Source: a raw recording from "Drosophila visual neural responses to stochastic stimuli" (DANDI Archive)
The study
The authors image neurons of the motion-detection circuit in the optic lobe of living fruit flies during visual stimulation. They alter ion channel expression in single cell types to ask how the timing of inputs to the direction-selective T4 (light edges) and T5 (dark edges) cells sets the speed tuning of motion detection.

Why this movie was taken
It is one recording of many, from a female fly whose label (T4T5_GC6f_CacRNAi) suggests a genetic control: cac RNAi transgene with no target cell type. T4 and T5 carry GCaMP6f, which brightens as calcium rises; two-photon excitation is at 930 nm. Left: fluorescence at fixed contrast. Right: dF/F against each pixel's 25th percentile in this clip, from -48% (black) to +453% (white), dim pixels damped. The clip covers 0 to 59.69 s in 195 frames, each averaging 4 raw frames (about 0.31 s per frame, using the stated 13 Hz; the series header says 3 Hz, taken to be an error). It is only the first 780 of 12762 raw frames. What was shown and when is not stored. Stripes or uniform flicker are probably stray stimulus light; existing motion correction can leave black margins and jumps; bleaching is uncorrected. Scale and orientation are unknown. The clip was not chosen for its content and may be uneventful.

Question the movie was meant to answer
Does calcium in T4 and T5 cells of this control fly change during the session, and if so where, when and for how long?

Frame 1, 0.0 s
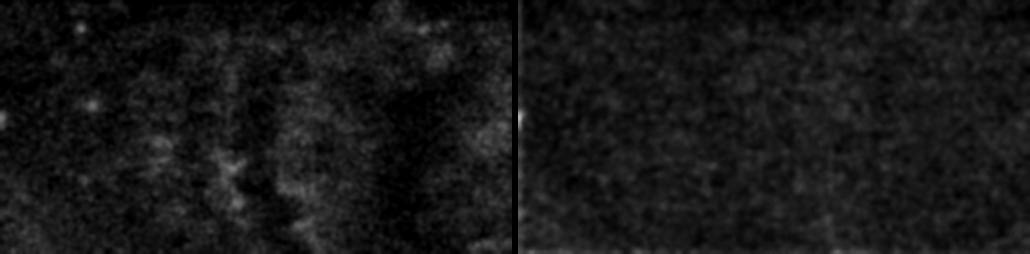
The T4 and T5 cells are near their resting calcium level as the clip opens: raw GCaMP6f fluorescence is dim and patchy, and dF/F is almost flat across the tissue. The small bright spot at the very edge of the field could be a motion-correction effect, so I would not call it a response.

From other work, T4 dendrites in medulla layer 10 compare inputs carrying light-edge signals, while T5 dendrites in lobula layer 1 do the same for dark edges. Inputs from neighbouring points in visual space arrive with different timing, so motion in the preferred direction depolarises the cell most. Voltage-gated channels then admit calcium, which GCaMP6f reports, and the axons deliver the output to four direction-specific lobula plate layers.

The study alters channels such as cacophony, the presynaptic Cav2-type calcium channel, to shift input timing. This fly probably carries the RNAi without a driver, so its channels should be intact and it gives the reference behaviour.

Here, labelled processes form irregular bands separated by dark, unlabelled tissue. These are probably neuropil layers, but I cannot assign them to medulla, lobula or lobula plate. The brighter clumps have no matching dF/F rise, so they probably reflect denser processes or more indicator rather than activity.

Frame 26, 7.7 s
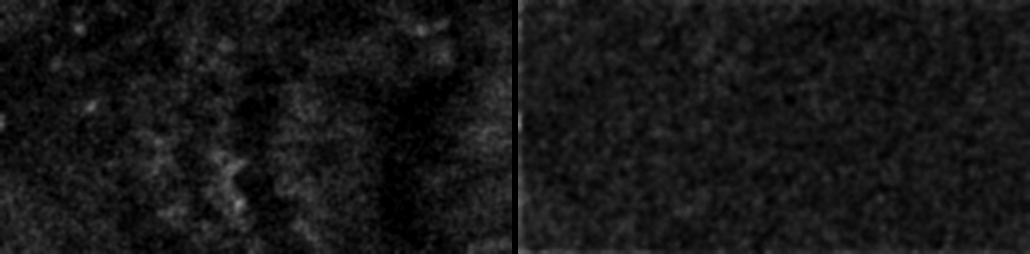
Two small sets of T4/T5 processes probably had brief calcium rises between 2.5 and 3.4 s, and the population is back near rest by 7.7 s. A small, already visible patch in the band next to the brightest resting clump rose first, in both raw GCaMP6f and dF/F. It stood about 100% above the surrounding dF/F at 2.5 s and had largely faded by 2.8 s. As it fell, a short, thin neurite outside the bands became bright at 2.8 s and was still visible at 3.4 s.

A brief, local input, visual or spontaneous, could depolarise a few neurites, open voltage-gated calcium channels and then be cleared by pumps and buffers, a time course GCaMP6f can follow. Because T4 and T5 are retinotopic, a small active patch could mean that only a few columns were driven. The neurite could belong to the same cells, but no connection between the two is visible. Neighbouring clumps barely changed and stayed in place, which argues against sideways movement, though a local focus shift remains possible. With single small events and no stimulus record, I cannot call this a motion response.

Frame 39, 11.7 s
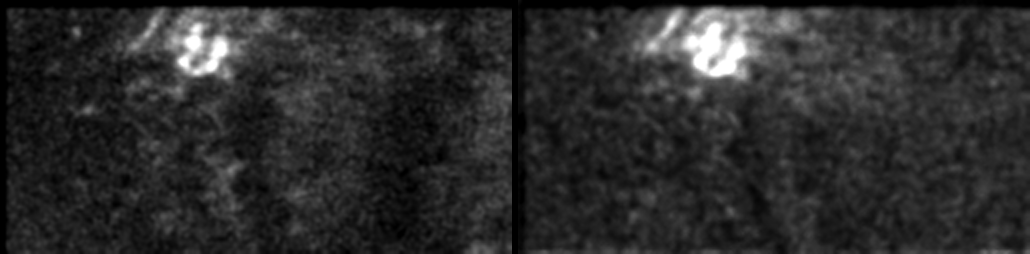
Separate groups of T4/T5 processes have become active in turn, and a strong burst is now under way at one end of the labelled band. The patch that was active at 2.5 s rose weakly at 8.3 s. Calcium then rose in the main bright clump, peaking at 9.2 to 9.8 s, with a diffuse rise across the dark gap from 9.8 s, and the clump was flat again by 10.5 s. By then processes at the field edge were brightening. A ring-like cluster beside them appeared at 11.4 s and reached the top of the dF/F range at 11.7 s with a nearby strand. Resting structures elsewhere kept their place and pattern, so calcium entry is the likely main cause rather than tissue movement, though a small focus change could add to it.

Meanwhile a diffuse signal has climbed from about 8.6 s everywhere, even in unlabelled tissue, so it is probably stray stimulus light rather than calcium. Other control flies show a similar light ramp near this time and activity between 11 and 14 s. The burst is therefore probably visual. T4 cells respond to moving light edges (PMC7069908), so a brightening scene makes them good candidates, though this indicator cannot separate them from T5.

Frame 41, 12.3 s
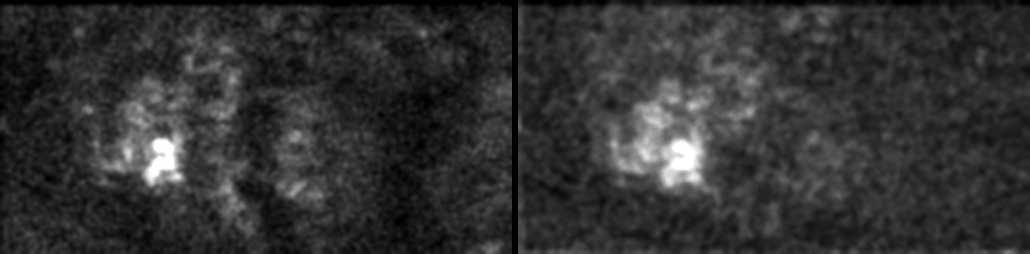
A group of T4/T5 processes is being recruited in sequence along the labelled band, away from the field edge where the burst began. By 12.0 s the ring-like cluster had dropped to a dim trail while separate puncta further along brightened. At 12.3 s a compact patch beyond these became near-maximal in raw GCaMP6f and dF/F, with weaker signal in its neighbours. Small nearby landmarks stayed in place, so a travelling calcium rise explains the shift better than tissue movement, though a focus shift may have steepened the fall of the first cluster.

Since T4 and T5 are retinotopic, an edge crossing the visual field could depolarise successive columns, each admitting calcium and then clearing it. The weaker signal across the dark gap moved the same way along the tissue, perhaps because a second neuropil layer was driven by the same input. With no stimulus record, separate local inputs arriving in order remain possible.

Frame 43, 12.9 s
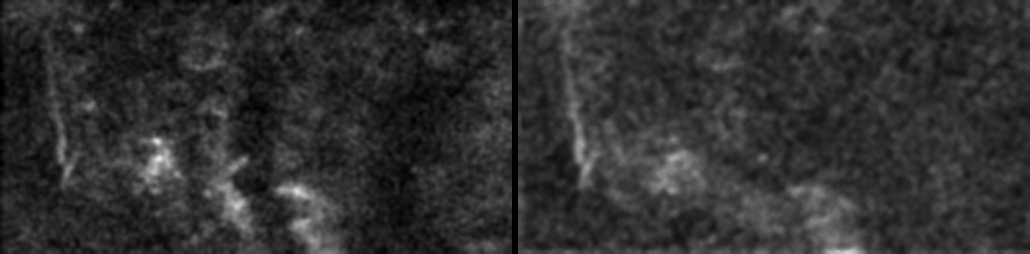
The calcium rise in the compact T4/T5 patch is ending as processes still further along the tissue become active. The patch stayed strong in raw GCaMP6f and dF/F at 12.6 s, though its internal pattern changed, then fell sharply by 12.9 s. Calcium entry has probably stopped there, leaving pumps and buffers to clear the cytosol. By 12.9 s, processes across the dark gap had brightened, strongest at the edge of the field, so the active region probably continues out of view.

A thin, forked neurite appeared beyond the patch's other side at 12.6 s and showed along more of its length at 12.9 s. Calcium may have risen along it, but a focus shift could also have exposed it.

The new sites across the gap lie further along the same axis as the band's advance, away from the end where the burst began. Both sides of the gap are therefore progressing in one direction, which fits a moving edge that drives matching retinotopic columns in two layers. The forked neurite runs outside the bands and may be a fibre of the active cells.

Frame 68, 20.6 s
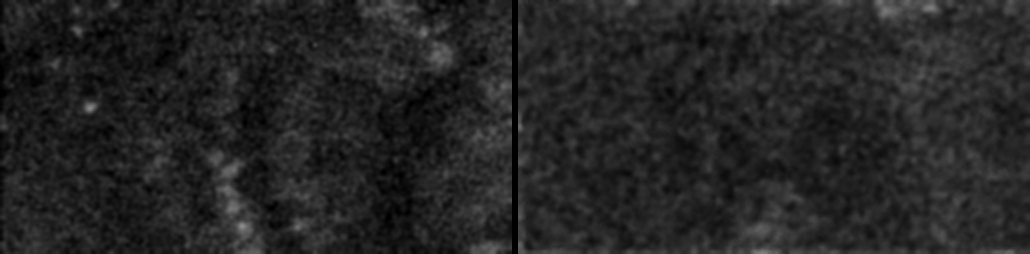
The T4/T5 population is again close to resting calcium, but two strong episodes came first. At 13.2 to 13.5 s calcium rose on both sides of the dark gap near the field edge opposite the burst's starting point: in the clump, an arc of band processes and a curved process across the gap, some over 200% above their surroundings. The burst thus ran along the whole visible tissue in roughly 2 s, as a moving edge would require. These sites had largely fallen by 14.5 s, when entry had probably stopped, although the curved process returned weakly at 16.6 s. The forked neurite was gone by 13.8 s, while a second thin fibre showed from 13.2 to about 14.2 s.

A single spot across the gap flashed at 18.5 s. Then a compact cluster, also across the gap but at the end where the burst began, rose at 19.7 s to about 270% above its surroundings at 20.0 s. It was nearly gone by 20.6 s, so it lasted about a second, as expected for brief input to a few columns.

Between these events a diffuse signal stayed about 30% above the opening level, even in unlabelled tissue. It adds evenly to the resting pattern, so it probably reflects continued stray stimulus light, not raised calcium.

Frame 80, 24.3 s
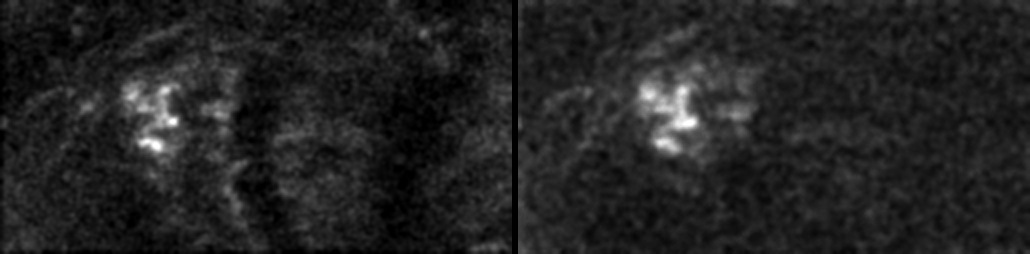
A new burst of activity has begun in T4/T5 processes after about 2.5 s near rest. A thin, curved neurite showed first, at 23.4 s, and at 23.7 s a compact spot at its end brightened, near the end of the band where the first burst began. A calcium rise in a connected fibre and arbor could explain the pair. By 24.0 s a cluster alongside the band was active, and at 24.3 s it was much stronger and lobed, with weaker spots next to it, fine fibres around it and a faint rise across the gap, while the first spot had faded.

The isolated punctum stayed in place and the original clump remained recognisable, so I favour calcium entry over tissue movement.

Activity has again moved away from the same end, as an edge driving successive retinotopic columns would do. This time the diffuse stray light had just fallen, by most of its earlier rise between 20.6 and 22.8 s, so a dark edge is a good candidate. T5 cells respond to moving dark edges (PMC7069908) and probably take part. Other control flies also become active between 23 and 26 s, which makes a spontaneous burst unlikely, although the stimulus itself is not recorded.

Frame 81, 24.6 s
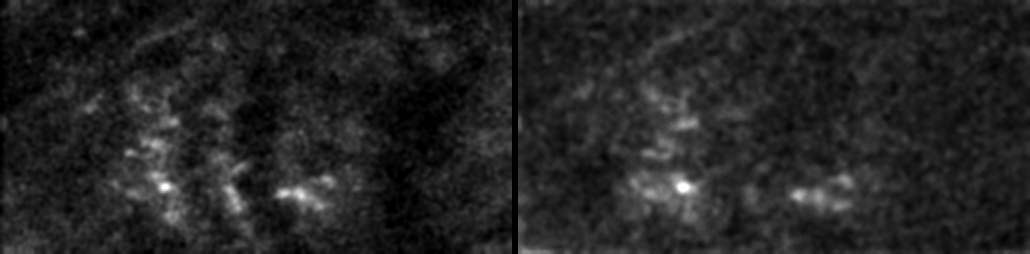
Calcium activity in the T4/T5 processes has shifted further along the tissue within about 0.3 s, in more than one band. The lobed cluster of 24.3 s has dropped to a dim remnant, while a small, near-maximal spot and weaker puncta have brightened further along in raw GCaMP6f and dF/F. A second group brightened across the dark gap, at roughly the same level as the new spot. The clump between them brightened in raw fluorescence but only slightly in dF/F.

Part of the fading cluster kept its shape and position, so calcium clearance explains its fall better than sideways movement, though a small focus change could contribute.

At 24.3 s too, weaker signals lay beside the main cluster and across the gap. Separate layers may therefore share a retinotopic input that moves across columns, in the same direction as the first burst. A sequence of separate local stimuli remains possible.

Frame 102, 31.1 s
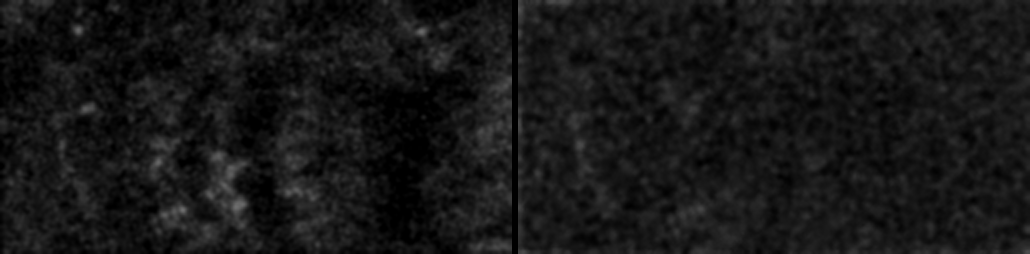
The second burst of T4/T5 activity has ended, and the population is back near resting calcium by 31.1 s, with dF/F almost flat. The sweep first ran on: at 24.9 s a fan of fine processes and part of the clump were active, and at 25.2 to 25.5 s spots on both sides of the gap lit up near the far field edge. This completes the same course as the first burst.

Other sites outlasted it. A small branched neurite, visible until about 25.8 s and weakly again near 27 s, occupies part of the lobed cluster active at 24.3 s, so it is a lingering piece of that cluster rather than a new step. Across the gap, a star-shaped patch with a thin straight process rose from 25.5 s, peaked at 26.2 s and was nearly gone by 28.9 s. That site lies back along the sweep's path, so it fits a single passing edge poorly. Its presence for more than two seconds probably reflects continued input and calcium entry, since other sites cleared faster.

A straight fibre outside the band was clearest near 25.2 s and could be traced until about 28.9 s. A weak arc in the band near the field edge came and went from 28.6 to 30.8 s, perhaps from small late inputs. The diffuse stray light has returned to its opening level.

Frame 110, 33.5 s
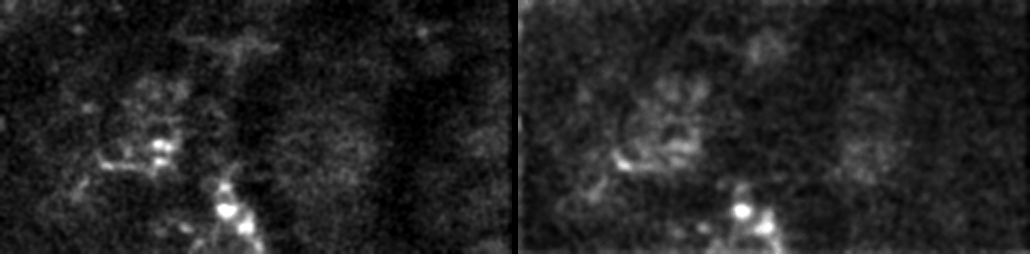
A third burst of T4/T5 activity is building, with a weak early stage and then sudden calcium rises. A small arc of processes near the field edge brightened at 31.4 s and had nearly gone by 32.0 s. By then a patch in the band beside the original clump and a smaller separate patch were modestly active. The former stayed level until 32.9 s, more than doubled at 33.2 s and remained raised at 33.5 s, while a thin neurite joining it brightened from 32.6 s. The early plateau probably reflects weak sustained input, and the later step stronger input or recruitment of more neurites.

A diffuse area across the gap rose by 33.2 s, then part of the clump became near-maximal within 0.3 s, perhaps as strong input opened many calcium channels. A focus shift could add to this jump, since resting structure nearby also changed.

Several sites now overlap, which fits one sweeping edge poorly. However, the strong rise comes about 10 s after the second burst began, as the diffuse stray light starts to climb again, and other control flies become active at nearly the same time. A brightening visual stimulus is therefore a likely cause, as in the first burst.

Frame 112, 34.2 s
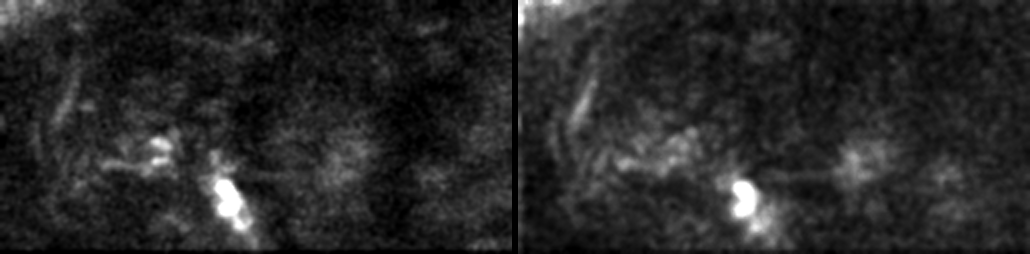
The third burst is shifting between groups of T4/T5 processes. The active part of the clump has spread: a neighbouring lobe joined the first near-maximal spot by 33.8 s, and the two formed one crescent by 34.2 s, so calcium entry probably continues there and recruits adjacent neurites. The patch in the band beside it peaked in dF/F at 33.8 s, then weakened along with its thin neurite, as expected if input there has stopped and calcium is being cleared.

The diffuse area beyond the clump became stronger and more compact, and a thin process running toward it from near the clump appeared at 33.8 s and persisted. Calcium may be rising along a fibre that joins the two sites, though I cannot trace it to one cell.

At the opposite side, a straight process went from faint to clear by 34.2 s as the nearby field edge brightened. This could be newly driven neurites, but the correction margin changed too, so a focus shift may contribute.

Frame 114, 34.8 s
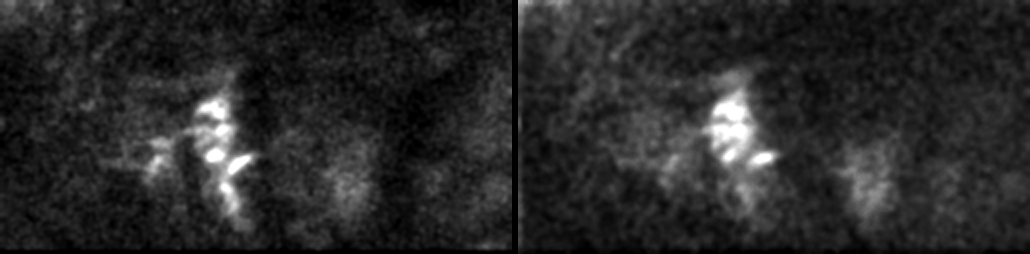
T4/T5 activity is moving progressively along the band containing the original clump. At 34.5 s the clump's active part was still near-maximal, while two compact spots beyond it and a short, tapered process beside them had brightened. By 34.8 s the spots had given way to a large multi-lobed cluster, and the clump had fallen to a weak dF/F signal. The raw GCaMP6f outline of the clump remains in place, so calcium clearance there and new entry further along explain the shift better than sideways movement, though a focus change may contribute. An edge driving successive retinotopic columns would fit.

The diffuse patch across the gap also spread and shifted, but the opposite way, unlike the shared shift I noted at 31.1 s. It may belong to a neuropil with a mirrored map, as the inner optic chiasm can produce, or receive a separate input.

The straight process and the patch on the other side of the clump have nearly faded, so calcium entry has probably stopped there.

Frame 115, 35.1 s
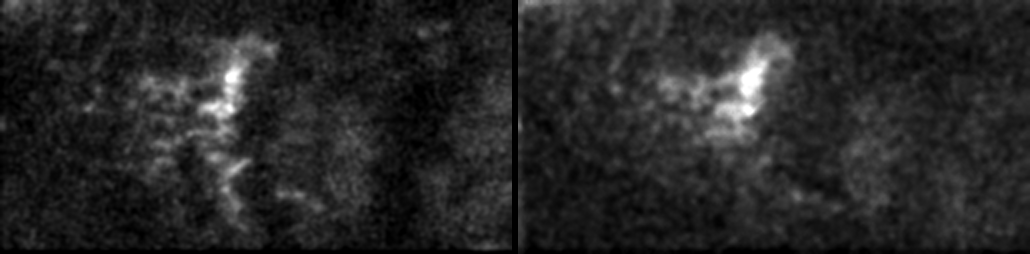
The calcium rise in T4/T5 processes has moved another step along the band, continuing the direction seen from the clump to the multi-lobed cluster. The strongest dF/F is now an elongated patch overlapping the cluster's far end and reaching beyond it, with a fainter hook of processes past that, while the cluster's near part has weakened. Three successive steps in under a second strengthen the idea of a moving edge driving neighbouring retinotopic columns. The direction is the reverse of the first two bursts, which ran from this end toward the clump and the opposite field edge. If those bursts followed edges moving one way, this one probably follows an edge moving back.

The short tapered process fell from near-maximal to a weak spot, yet its raw GCaMP6f outline remains in place, so calcium clearance probably explains most of the drop. Losing so much in 0.3 s is quick for GCaMP6f, and a small focus change may help.

A mesh of fine neurites on the side away from the gap rose weakly, perhaps branches of the active cells. Across the gap the diffuse patch is fading, while a thin process near it brightened slightly.

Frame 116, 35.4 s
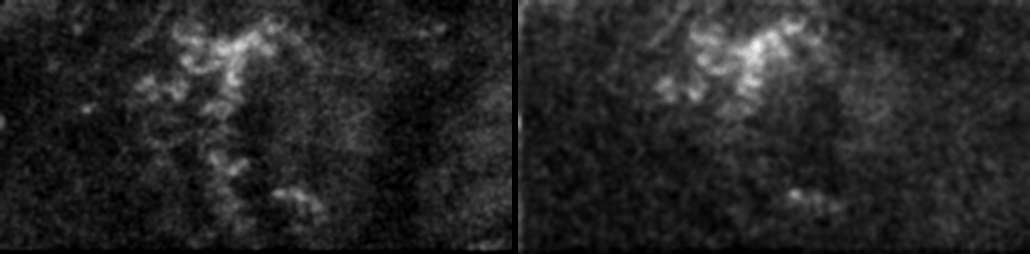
The calcium rise in the T4/T5 processes has moved a fourth step the same way along the band, while weakening and spreading to more neurites. The elongated patch has fallen from near-maximal dF/F to a moderate level as the hook beyond it strengthened and small spots appeared past its end, so clearance behind and new calcium entry ahead would fit a moving edge reaching further retinotopic columns.

The sideways spread is new: curved, beaded neurites on the side away from the gap now form lobes linked to the active band. These may be branches or terminals of the same cells, or neighbours sharing the input. The isolated punctum stayed in place, which argues against sideways movement, but the resting tapered process lost its forked outline, so a focus shift may contribute.

Across the gap, the thin process brightened further in raw GCaMP6f and dF/F. The faint diffuse signal now extends the same way as the band's activity, which weakens my mirrored-map suggestion.

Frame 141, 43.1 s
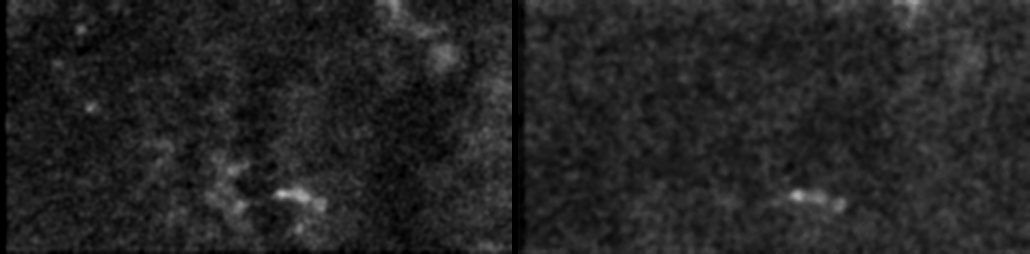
The third burst has ended, and the T4/T5 population returned close to resting calcium before a few processes became active again. Calcium entry did not stop everywhere at once. At 35.7 s the lobed neurites were still raised near the band's end while processes at the matching end across the gap became active, then faded by about 36.3 s. The burst had therefore reached the same end on both sides, as an edge crossing matching columns would require. Across the gap near the opposite field edge, the thin process kept a weak signal to 36.6 s and had lost it by 37.8 s.

The population was then locally quiet for about four seconds. Its diffuse signal was not at the opening level but more than 20% above it, in unlabelled tissue too, so stray stimulus light had probably risen again, as it did after the first burst.

A faint rise appeared around the thin process by 41.8 s, and by 43.1 s it was clearly bright along its length in raw GCaMP6f and dF/F. The same neurite has probably been driven again, by visual input or spontaneously. The original clump stayed near rest, so the activity is local. A separate spot at the field edge also rose. Nearby processes emerged gradually in raw fluorescence with little dF/F, so slow focus drift may contribute there.

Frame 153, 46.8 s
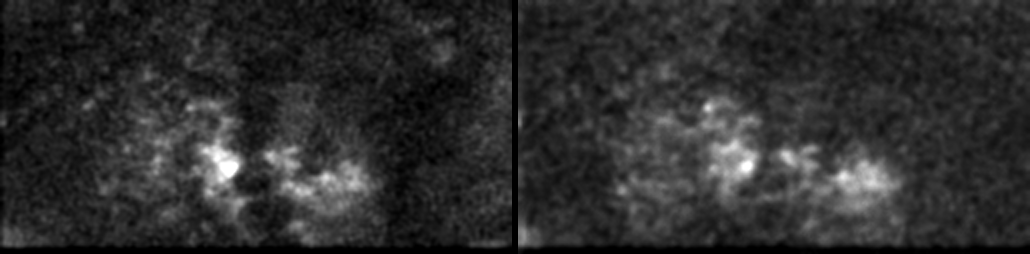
A fourth burst is recruiting T4/T5 processes on both sides of the dark gap, after about a second near rest. The thin process across the gap had mostly lost its signal by 43.7 s and was flat in dF/F by 44.3 s, as expected when calcium entry stops.

At 45.5 s, calcium rose on both sides of the gap near the field edge. At 45.8 and 46.2 s one spot across the gap was near-maximal while puncta and fine neurites in the band brightened. By 46.8 s that spot had faded, and activity had moved away from the field edge on both sides, into a broad mesh in the band and a lobed cluster across the gap. This matching direction supports a shared retinotopic input, perhaps a wide moving edge, and further weakens my mirrored-map idea. The direction is that of the third burst, the reverse of the first two. A weak ring of processes at the band's far end rose at 45.8 s, out of order, so a second small input is also possible.

Strong bursts have begun near 11.4, 23.4, 33.2 and 45.5 s, with smaller events near 20 and 43 s. Intervals of 10 to 12 s suggest a repeated stimulus, and other control flies are active between 45 and 49 s as well.

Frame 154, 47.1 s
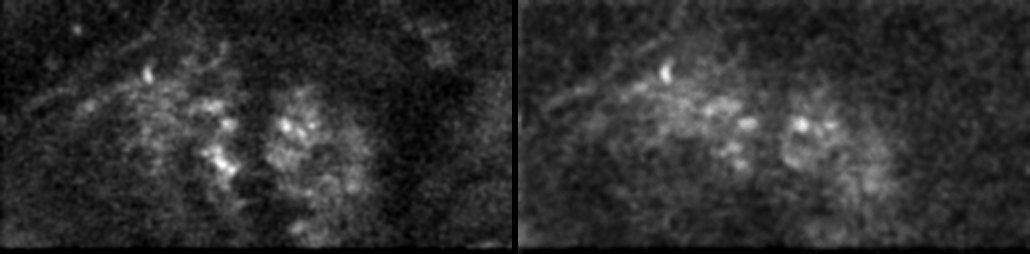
The fourth burst is moving on through the T4/T5 processes, in the same direction on both sides of the dark gap. Across the gap, the lobed cluster has weakened, while two compact spots and a diffuse, lobed area farther from the field edge rose in both raw GCaMP6f and dF/F. In the band, the strongest spot fell to a weak dF/F signal although the original clump stays visible in raw fluorescence, so calcium is probably being cleared there. Beyond it, a small crescent and surrounding mesh brightened. This parallel advance strengthens the idea of a retinotopic input shared by two layers, such as a moving edge, though the stimulus remains unknown.

Thin, straight fibres also appeared, running from near the crescent away from the gap. Calcium may be rising along neurites of the active cells, but the isolated punctum became clearer in the same frame, so returning focus could have helped expose them.

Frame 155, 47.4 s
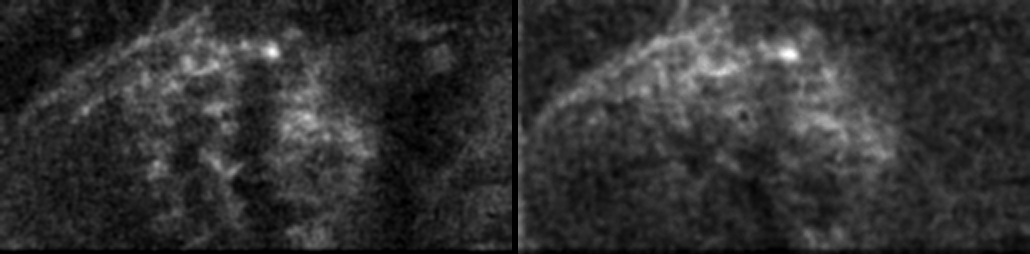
The calcium rise in the T4/T5 processes has advanced again, leaving the part of the band around the original clump near rest. There, dF/F is almost flat while the clump's raw GCaMP6f outline remains, now more forked, so calcium is probably being cleared behind the active zone. Ahead of it, the small crescent has gone and an arc of mesh is active. A new near-maximal spot marks processes at the far end of the dark gap, where the labelled tissue of the two sides comes closest.

Across the gap, the two compact spots have faded to a diffuse signal along that neuropil's outer side. Fading near the field edge with new activity beyond it on both sides continues to fit a shared, moving retinotopic input.

The straight fibres are now raised along a longer course bordering the band, perhaps a bundle of neurites from several active cells. The isolated punctum has dimmed, however, so a focus shift may contribute to the fibres' appearance and the crescent's abrupt loss.

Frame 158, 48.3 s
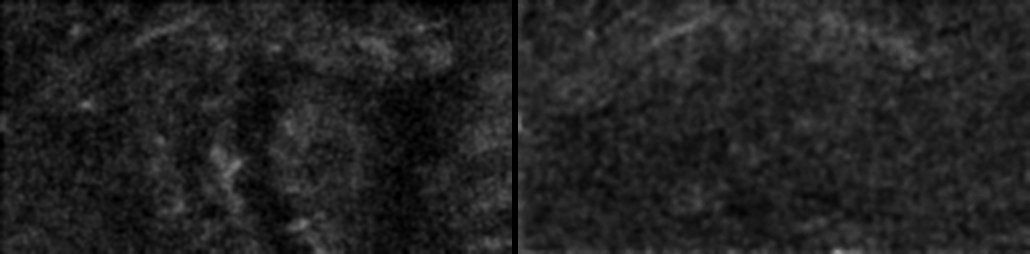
The fourth burst has swept to the far end of the dark gap and is ending about 3 s after it began. At 47.7 s, calcium rose in an arc of near-maximal spots where the labelled tissue of the two sides comes closest, as the mesh and the outer side of the neuropil across the gap fell. By 48.0 s those spots were weak and a moderately raised patch lay farther round the arc. By 48.3 s dF/F was nearly flat. Activity leaving the field edge first and this end last fits retinotopic columns driven in order, perhaps by a moving edge, with calcium cleared behind it.

The straight fibre bundle strengthened at 47.7 s, was still raised at 48.0 s and left only a trace by 48.3 s. It may carry neurites of the cells active in the arc. The isolated punctum and the original clump remain visible in raw GCaMP6f, so falling calcium explains the loss better than defocus.

